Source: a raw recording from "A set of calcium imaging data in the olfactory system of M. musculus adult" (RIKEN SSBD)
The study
Two-photon GCaMP imaging in living adult mice of olfactory sensory neurons, their axon terminals in glomeruli, and mitral/tufted cells, comparing activity during nasal airflow and during odors at several dilutions.

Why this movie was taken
It is one trial of a concentration series (amyl acetate 1:100, 1:900, 1:2700, 1:8100, and a no-odor blank). This is the 1:100 trial, the strongest in the list; odor and dilution are inferred from the label 'Aa100'. The mouse is tracheotomized, with artificial sniffing at one cycle per 0.6 s (inferred). Mitral/tufted cells express GCaMP3, brighter when calcium rises; that these are dendrites in glomeruli is inferred. Both panels show the same 509 x 24 µm strip, 0.66 µm per displayed pixel. Top: fluorescence, lightly smoothed. Bottom: dF/F against the mean of 48-53 s, blurred 4 µm: black no change, red +30%, yellow +80%, white +150% or more, blue -25%, cyan -50%. The movie has 207 frames, 0.106 s apart, each the mean of 3 scans, covering 48.0-69.8 s of a 73 s recording. Stimulus times are not recorded; onset near 55 s is inferred from other trials of the series. No motion or bleaching correction, so movement or focus shifts can mimic dF/F changes.

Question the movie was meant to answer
Does mitral/tufted calcium change around the time of this odor trial, and if so where, when and in which direction?

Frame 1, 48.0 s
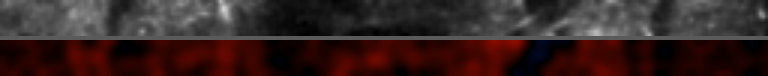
Mitral and tufted cells, the output neurons of the olfactory bulb, are being watched here through GCaMP3, which brightens as their calcium rises. Each cell normally sends a primary dendrite into one glomerulus, where axons of sensory neurons sharing a single odorant receptor excite it with glutamate. Periglomerular and other local interneurons hold that excitation back, so an odor can raise calcium in some glomeruli and lower it in others. Airflow alone can also drive sensory neurons, many of which are mechanosensitive, so artificial sniffing may keep the output cells partly active before any odor arrives. Strong amyl acetate will test how that ongoing activity changes.

The labelled neuropil forms granular patches, probably dendritic tufts of several glomeruli, separated by dim gaps that may be interglomerular space or vessels. Oblique bright processes beside one gap are probably dendrites.

The network appears to be at rest before odor: calcium signal sits slightly above its 48–53 s mean across most of the strip, by about 3–10%, without one glomerulus standing out. This broad, weak elevation could be sniff-coupled activity, early bleaching or a small focus shift; one frame cannot separate them. The narrow decrease along the oblique gap is about as large as frame-to-frame noise there, so it is evidence for neither inhibition nor movement.

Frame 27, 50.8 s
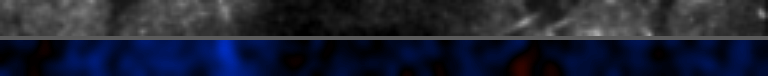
The output neurons are being driven rhythmically before any odor. Calcium in the glomerular patches rises and falls about every 0.6 s, five times between 48.0 and 50.8 s, matching the artificial sniff. Airflow probably excites mechanosensitive sensory neurons at each sniff, and their axons release glutamate onto the tufts. The swings are small, about ±7% around the single bright process and ±5% in most other bright neuropil, and no patch holds a change. GCaMP3 can follow them: its own calcium-release half-time at 37 °C is about 0.13 s (from the off-rate in PMC4630588). The broad low at 50.8 s, deepest along the process at about -15%, is one trough of this cycle, not bleaching or inhibition.

The patches are not in step. The neuropil just beyond the oblique dendrites crests about 0.15 s after the dim middle region, so it is high at 49.4 s when the middle has already fallen and low at 50.3 s while its neighbors rise. Glomeruli receiving airflow-driven input at different moments would behave this way. Some focus movement may ride on the rhythm, but the tissue barely shifts sideways, by less than 0.1 µm per cycle.

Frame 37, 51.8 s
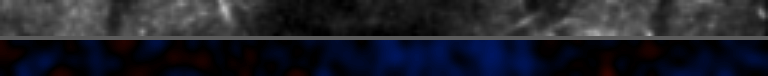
The sniff-locked rhythm continues unchanged, so the output neurons are still at their pre-odor baseline. Tufts around the single bright process are low near 50.8 and 51.4 s and high near 51.1 and 51.7 s, again one cycle per 0.6 s and no larger than before. These falls take about 0.3 s, which GCaMP3 can follow if calcium itself clears quickly, so they need not be movement. A timing that has held since the start of the movie fits the artificial sniff, whereas the animal's own breathing, bypassing the nose through the tracheotomy, would match it only by coincidence.

The neuropil just beyond the oblique dendrites is still slightly raised at 51.3 s when its neighbors are already low, because it runs later in the cycle. The dim middle region is early: it is already dimming at 51.8 s while the process patch is at its mean. These offsets suggest that glomeruli receive or pass on airflow-driven input at their own phases. No patch shows lasting excitation or inhibition.

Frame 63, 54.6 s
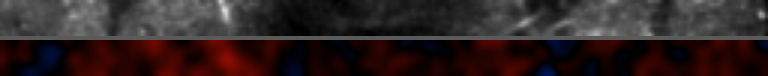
The output neurons have still not left baseline at 54.6 s, just before the inferred odor onset; they go on cycling with each sniff. Tufts around the single bright process crest near 52.2, 52.9, 53.5 and 54.0 s and are rising again at 54.6 s. Each swing is about ±7%, slightly more along the process, so the high at 54.6 s is another crest and not an odor response.

The order across the strip is stable too. The dim middle region and the neuropil between it and the oblique dendrites rise first, the process patch follows by about 0.1 s and the neuropil just beyond the dendrites by about 0.15 s. A fixed sequence repeated over many cycles would suit glomeruli with different airflow phases better than irregular drift, although small focus movements at the same rate may contribute to the fading and return of fine spots.

A convincing odor response must outlast or exceed these swings, or break their rhythm.

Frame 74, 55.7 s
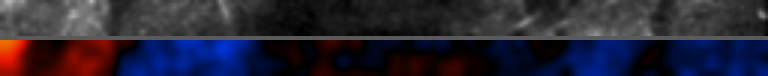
Mitral and tufted tufts in one patch of neuropil, at the end of the strip farthest from the oblique dendrites, have probably begun to respond to amyl acetate. Their calcium signal is at baseline at 55.5 s, then climbs to about +30% on average and +50% in its outer corner by 55.7 s, well above any earlier sniff crest. Strong glutamate input from odor-activated sensory axons could produce so steep a rise. The same patch rises strongly at every weaker dilution but only to about +13% in the no-odor trial, so most of this rise is probably odor; it must persist.

The brighter patch beside it, up to the first gap, rises to about +13% at 55.2–55.3 s, returns near baseline and rises again. In the no-odor trial it reaches about +40% at this time, so its early rise cannot be assigned to amyl acetate; a change in airflow or leftover odor could drive it.

Beyond that gap, the tufts around the single bright process fall to about -11%, and the process to -16%, just past their deepest pre-odor lows. Inhibition or lost sensory drive may be starting there. The neuropil beyond the oblique dendrites is low as well, but no lower than its usual sniff troughs.

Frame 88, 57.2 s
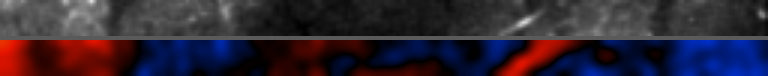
The odor now separates the glomeruli into excited and suppressed. Tufts at the strip's end hold their rise, about +22 to +41%, cresting near 55.8, 56.3 and 56.9 s as glutamate input renewed at each sniff would make them. The dip to about +5% in the brighter patch beside them at 56.7 s is a trough of the same cycle; this patch rises as much or more without odor.

The far-end neuropil does something new. From 55.9 s it stays at about -11 to -14%, and its sniff rhythm, about ±5% before, disappears. The neuropil just beyond the oblique dendrites flattens too, at about -6 to -10%. In the no-odor trial both keep cycling. Amyl acetate has therefore probably suppressed their airflow-driven activity, through inhibition driven by active glomeruli or through weaker sensory input. In other mice, suppressed mitral/tufted calcium nearly always came with reduced glutamate input (PMC8059884). Plain displacement does not readily explain a lost rhythm.

Tufts around the single bright process sink to about -17% at 56.5 s and start to recover by 57.2 s. The oblique dendrite brightens from 56.7 s, to about +14%, while looking longer and sharper; calcium and entry into focus may both contribute.

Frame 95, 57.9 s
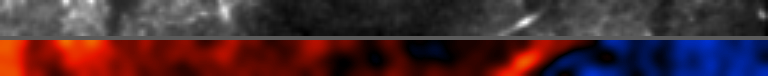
The tufts around the single bright process are escaping their initial suppression. Their sniff rhythm returns first below baseline, with a crest near -2% at 57.3 s and a low of -8% at 57.6 s, then lifts to about +14% by 57.9 s, with +19% along the process. Each sniff may now deliver enough glutamate to overcome inhibition. The crests come about 0.2 s later than this patch's pre-odor rhythm predicts, so the odor is changing when in the sniff these tufts fire as well as how much. The process and its fine beaded branches sharpen with each crest, as thin labelled dendrites would if they brighten against dimmer surroundings; refocusing may add to it.

The two end patches keep their rise, about +30–43% at their crests, more than two seconds after it began. The outermost edge peaks at 57.4–57.5 s, falls to about +31% and is climbing again at 57.9 s, still one cycle per sniff.

The neuropil beyond the oblique dendrite stays low and nearly flat, about -5% nearby and -13% at the far end. It does not share the pulsing next door, which favors continuing suppression.

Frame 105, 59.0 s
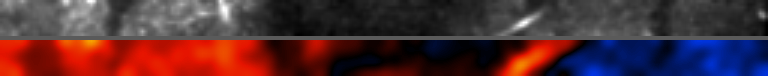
The tufts around the single bright process now pulse strongly with each sniff: about +3% at 58.2–58.3 s, +25% at 58.5 s, +9% at 58.8 s and +29% at 59.0 s, rising more along the process. Odor-driven glutamate input renewed at each sniff would produce this, and falls of 0.2–0.3 s are within reach of GCaMP3.

The timing of these pulses has moved. Before odor this patch crested about 0.1 s after the dim middle region; now it crests about 0.4 s after it, nearly half a cycle later. The same change occurs at all weaker dilutions and not in the no-odor trial, so it is probably an odor-specific phase shift in the neurons, a signal that odor identity could ride on. The outermost edge shifts the other way, slightly earlier, and crests 0.1–0.2 s after the process patch instead of almost together with it.

The brighter end patch holds about +31–41% with weaker pulses and a hotspot near +55%, strengthening the case for a sustained response there.

Beyond the oblique dendrite, neuropil stays low and flat, about -8% nearby and -13% at the far end. Neuropil that pulses with every sniff in clean air but falls silent in odor is probably being suppressed. The dendrite keeps its rise of about +25–30%.

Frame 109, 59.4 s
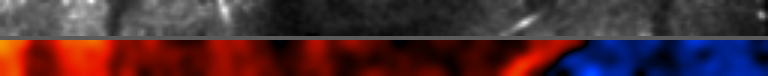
The tufts around the single bright process complete another sniff cycle: calcium signal peaks at 59.1 s, near +36% in the mesh and +48% along the process, then falls to about +13% by 59.4 s. Highs near 57.9, 58.5 and 59.1 s match the 0.6 s sniff, as they would if each odor-laden sniff renewed glutamate input to this patch. A fall over about 0.3 s is fast but compatible with GCaMP3, so the modulation can be largely real calcium. The fine branches blur as the signal drops, so some focus movement locked to the airflow may still enlarge it.

The outermost edge follows about 0.1–0.2 s later, peaking near +49% on average at 59.2–59.3 s, with its brightest part close to +65%, while the process patch is already falling. Two glomeruli at different sniff phases would do this. Between them, the brighter patch holds about +35%.

The neuropil beyond the oblique dendrite remains low, about -11%, without pulsing, more than three seconds after its dip began. Continued suppression of airflow-driven activity is the likelier reading, because the rest of the strip is still cycling.

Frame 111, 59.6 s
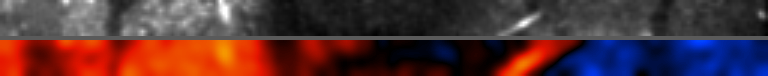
The tufts around the single bright process make their strongest rise so far: calcium signal climbs from about +13% at 59.4 s to +40% at 59.6 s, and to +51% along the process. The rise comes on the 0.6 s sniff schedule, and successive highs have grown since 57.9 s. Repeated odor sniffs could build this through stronger glutamate input, fading inhibition or calcium left over from the previous cycle, whereas movement of constant size would not readily give growing peaks. The rise also fills the neuropil quite evenly between the first gap and the dim middle region, as tufts sharing one glomerulus would. Fine branches sharpen again, so refocusing may add a little.

The outermost edge falls to roughly +33% and the brighter patch eases slightly, both near the low point of their own cycle, which runs slightly later than the process patch. The dim middle region is at a weak low too, around +6% on average and near baseline in places, so this is not inhibition. Beyond the oblique dendrite the neuropil remains low and flat.

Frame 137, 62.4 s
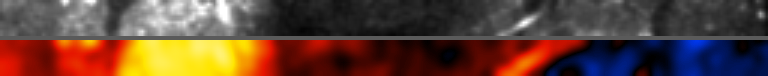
The tufts around the single bright process reach the strongest calcium rise in the strip, but in two steps. From 59.7 to 61.5 s they pulse with each sniff on a plateau, with crests of about +43–50% and troughs of about +23–25%. After 61.7 s the pulsing stops and the signal climbs smoothly to about +85% by 62.2 s and +88% at 62.4 s. The mesh keeps its fine contrast and the first gap stays relatively darker than before, so refocusing is a poor explanation.

This surge probably marks the end of the odor. At weaker dilutions the same patch begins to fall about 6.5 s after odor onset, which here would be near 62 s. Amyl acetate at 1:100 may recruit enough inhibition, or saturate the sensory neurons enough, to hold these tufts back, so that falling concentration releases them. Mitral/tufted glomeruli that respond less at higher concentrations are common (PMC11908152).

The brighter end patch holds about +25–40%, while crests at the outermost edge decline from about +42% to +28%, perhaps through adaptation.

Beyond the oblique dendrite, the neuropil stays flat at about -11 to -13% until about 61.6 s, then begins to lift.

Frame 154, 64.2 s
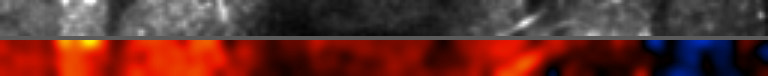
The tufts around the single bright process are losing their calcium response: signal holds near +90% to 62.7 s, eases to about +73% by 63.2 s and drops to about +34% by 64.2 s. The mesh stays resolved as it dims, so this is mostly falling calcium rather than defocus. The decay is smooth, almost without sniff pulses, as if these tufts no longer receive useful input with each sniff, and it is far slower than GCaMP3 itself, so calcium or residual odor input is leaving over about 1.5 s. The brighter end patch does not follow, instead edging up to about +40%; at weaker dilutions it has returned to baseline or below by now, so its persistence belongs to this strong odor.

Neuropil just beyond the oblique dendrite regains its sniff rhythm, with crests near +11% at 63.7 s and +13% due after 64.2 s as it climbs again. The far end begins to pulse weakly while still below its mean. Return of the pulsing along with the level fits release from suppression as the odor clears.

The dim middle region cycles with highs near 62.3, 62.9, 63.6 and 64.2 s, so the sniff itself has not stopped; only the process patch has stopped following it.

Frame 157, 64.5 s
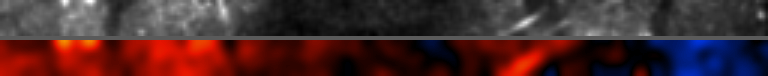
Most of the strip now dims together, as the falling phase of the sniff cycle rather than a new change in one glomerulus. From 64.2 to 64.5 s, signal drops by about 16 percentage points in both the brighter end patch and the neuropil on the middle-region side of the oblique dendrite, and by about 5–7 points in the outermost edge and dim middle region. The timing fits a trough after the 64.2 s high. Airflow-driven input falls everywhere between sniffs, and GCaMP3 can follow a drop over 0.3 s; a small movement with each sniff may add to it.

The tufts around the single bright process fall as well, from about +34% to +24%, but this continues their steady decay, so some odor-evoked calcium probably remains there.

Neuropil just beyond the oblique dendrite crests slightly later, near +13% at 64.3 s, and is back near baseline at 64.5 s. The far end dips to about -10%. Both are pulsing again after being flat during the odor, so airflow-driven activity is returning there even though the far end's average level is still low.

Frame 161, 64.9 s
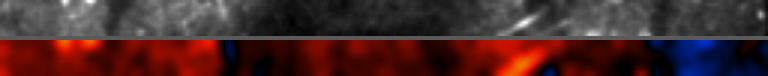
The strip's sniff cycle turns up again. The dim middle region crests at 64.7–64.8 s, about 0.6 s after its 64.2 s high, and the far-end low shallows to about -5% at 64.8 s. The largest swing is in the neuropil on the middle-region side of the oblique dendrite: signal climbs from about +11% to +32% by 64.7 s, then falls to about +21% by 64.9 s. Sniff-driven glutamate input could produce this, and the swing is now larger than before odor, so these tufts may have become more responsive to airflow. A fall over 0.2 s is near the limit of what GCaMP3 can follow, so some airflow-locked movement may contribute.

The tufts around the single bright process do not join this crest. They ease from about +24% to +16%, as if calcium from their odor response is still clearing with little renewed input. One flank of the process slips below baseline while its mesh stays raised; the tissue has drifted sideways by roughly half a micrometer since baseline, which could cause that without inhibition.

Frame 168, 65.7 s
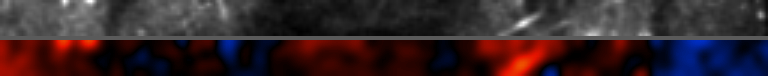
The tufts around the single bright process have now lost their odor response. Their signal falls from about +16% at 64.9 s to baseline by 65.7 s, with almost no lift at the strip-wide crest near 65.4 s. Before odor these tufts pulsed by about ±7% with every sniff, so their airflow drive has not returned although the sniff continues next door. Adapted sensory neurons or lingering inhibition could leave them silent. The process stays slightly below its mean.

Tufts in the end patches are also weakening but lag behind: the outermost edge crests near +23% at 65.2–65.4 s and is about +16% at 65.7 s, while the brighter patch goes from about +25% to +10% with small hotspots persisting. Separate glomeruli could have different decay times.

The neuropil on the middle-region side of the oblique dendrite crests again, near +31% at 65.4 s, about 0.6 s after its last high, and the patch just beyond the dendrite follows at 65.5 s, near +15%. Sniff-driven input fits both. The far end lifts to about -3% with this crest and sinks to -9% by 65.7 s, so its sniff rhythm is recovering ahead of its average level.

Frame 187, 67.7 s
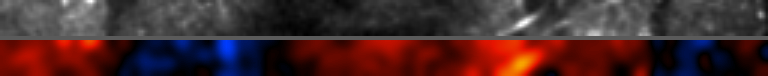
The tufts around the single bright process have passed from a fading odor response to a silent state slightly below baseline. Their mesh is near zero through 66.6 s and about -3 to -6% from 66.9 s, with the process itself at about -10 to -15%, and their sniff pulses are only ±1–2%. At weaker dilutions the same patch falls further, to about -17 to -20%, and also stops pulsing, while without odor it keeps cycling. The undershoot is therefore probably an aftereffect of the odor: adapted sensory neurons giving less airflow-driven input, or lingering inhibition. Uniform bleaching is unlikely because other regions stay raised.

The end patches have nearly stopped declining, with the outermost edge at about +13–21% and the brighter patch at about +10–17%, so a small odor effect persists there.

The oblique dendrite stays near +30–35%, brighter along its core, while the neuropil on its middle-region side swings with crests near 66.0, 66.5, 67.1 and 67.7 s. The dendrite's steadier rise could be calcium or a lasting change of focus. The far end pulses again, from about -9 or -5% in troughs to about +2% at its crests, so suppression there is waning.

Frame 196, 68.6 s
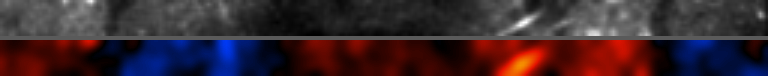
The tufts just beyond the oblique dendrite now overshoot their pre-odor level as they cycle with the sniff. Their calcium signal is about +16% at 67.9 s, +5% at 68.1 s and +21% at 68.5 s. The swings are somewhat larger than before odor, and the raised level appears late in most odor trials but not in the no-odor one. Rebound after suppression, with sniff-driven glutamate input, could produce this. Bright spots in this patch sharpen at both highs, as they would if thin dendrites brighten, though refocusing may contribute.

The dim middle region crests earlier, near 67.8 and 68.3 s. A lead of this kind was already present before odor, so the ordinary airflow sequence between glomeruli has been restored here.

The tufts around the single bright process touch baseline at 67.9 s, then settle near -8%, with the process near -18%, so their undershoot persists and they still barely follow the sniff. The far end swings between about +2% near 67.8 and 68.4 s and -6 or -7% at 68.1 and 68.6 s: its rhythm is back to most of its original size, with an average just below baseline.

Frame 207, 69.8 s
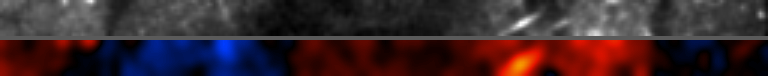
The output neurons end the movie without returning fully to their pre-odor state. Tufts just beyond the oblique dendrite keep cycling with the sniff, with highs of about +27% at 69.1 s and +23% at 69.6–69.7 s and a low near +9% at 69.4 s. The dim middle region again brightens earlier, by 68.9 and 69.5 s. Sniff-driven input arriving at different phases fits this, since the same order was present before odor. The oblique dendrite dims briefly to about +19% at 69.3 s, so some movement is still mixed in.

The far end now lifts to about +3% at 69.1 s and +6% at 69.6 s, with troughs of about -4%. Its average and rhythm are close to their pre-odor values, so suppression there has nearly worn off.

Tufts around the single bright process remain about -8 to -12%, with the process near -20%, shallower only at 69.6 s and still nearly without sniff pulses. The end patches are still slightly raised, about +10–15% at the outermost edge and +5–10% in the brighter patch. Over the whole trial, the best-supported odor effects are the process patch's delayed excitation with its shifted sniff timing, and the suppression of airflow-driven cycling beyond the dendrite.

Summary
Mitral and tufted cells receive glutamate from sensory axons in glomeruli, while local interneurons restrain them and spread inhibition between glomeruli. GCaMP3 reports the resulting calcium, with some tissue movement mixed in.

From 48.0 to about 55.5 s, the tufts cycled by about ±5–7% every 0.6 s, in step with the artificial sniff, each patch at its own fixed phase. At 55.7 s the outermost end patch rose; it pulsed at roughly +25–49% and was near +10–15% at the end. The patch around the single bright process first sank to about −17%, then pulsed upward from 57.8 s, nearly half a cycle later than its pre-odor timing. It held crests of +43–50% until 61.5 s, surged smoothly to about +90% at 62.7 s, reached baseline by 65.7 s and ended near −10%, no longer following the sniff.

Neuropil beyond the oblique dendrite stayed low from about 55.7 s, around −10% nearby and −13% at the far end, and lost its sniff rhythm until about 62–63 s. The nearer part then cycled above baseline; the far end reached baseline at its crests from about 66.6 s. The dendrite brightened from 56.7 s and stayed about +30%, through calcium, a change of focus, or both.

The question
Yes, in both directions. Calcium rises in the end patches at 55.7 s, close to the inferred odor onset, and later in the process patch, which is strong at 59.6 s, strongest from 62.4 to 62.7 s and largely faded by 64.9 s. Calcium falls beyond the oblique dendrite (59.6 s, with recovery under way by 64.9 s), early in the process patch (55.7 s) and again late (69.8 s).

The other trials of the series separate odor from airflow. Without odor, the process patch shows only its ordinary sniff cycle and the far end keeps pulsing at only slightly lowered signal, whereas all four amyl acetate dilutions excite the process patch, shift its sniff phase and silence the far end. The brighter end patch is the exception: it rises to about +40% without odor, so its early rise is not odor-specific. That blank response could be an airflow change or leftover odor. The imaging plane differs slightly between trials, stimulus times are not recorded, and each condition is one trial, so sizes should be compared cautiously.

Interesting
1. The strongest odor excites the process patch late. At 1:100 it is suppressed for over a second and passes +15% about 3 s after the end patch rises, against about 1 s at weaker dilutions, and it surges when the odor probably ends. Strong odor may recruit inhibition or saturate sensory neurons, and falling concentration may release the tufts. Confidence is moderate. Repeated trials with timed odor and sensory axons imaged in the same glomerulus would test this.

2. Odor moves the process patch's pulses from about 0.1 s to about 0.4 s after the dim middle region, at every dilution and not in the blank. Such a shift could carry odor identity independently of concentration. Confidence is fairly high, because the middle region's own timing barely changes; a calcium-insensitive reference label would exclude movement.

3. The far end loses its airflow rhythm while its signal sits at its floor, at all dilutions, and recovers afterward. Lateral inhibition is one cause; reduced glutamate input is another, since suppressed mitral/tufted calcium elsewhere nearly always came with suppressed glutamate (PMC8059884). Confidence in suppression is fairly high, in its cause low. Imaging glutamate and calcium together, with GABA receptors blocked locally, would separate them.

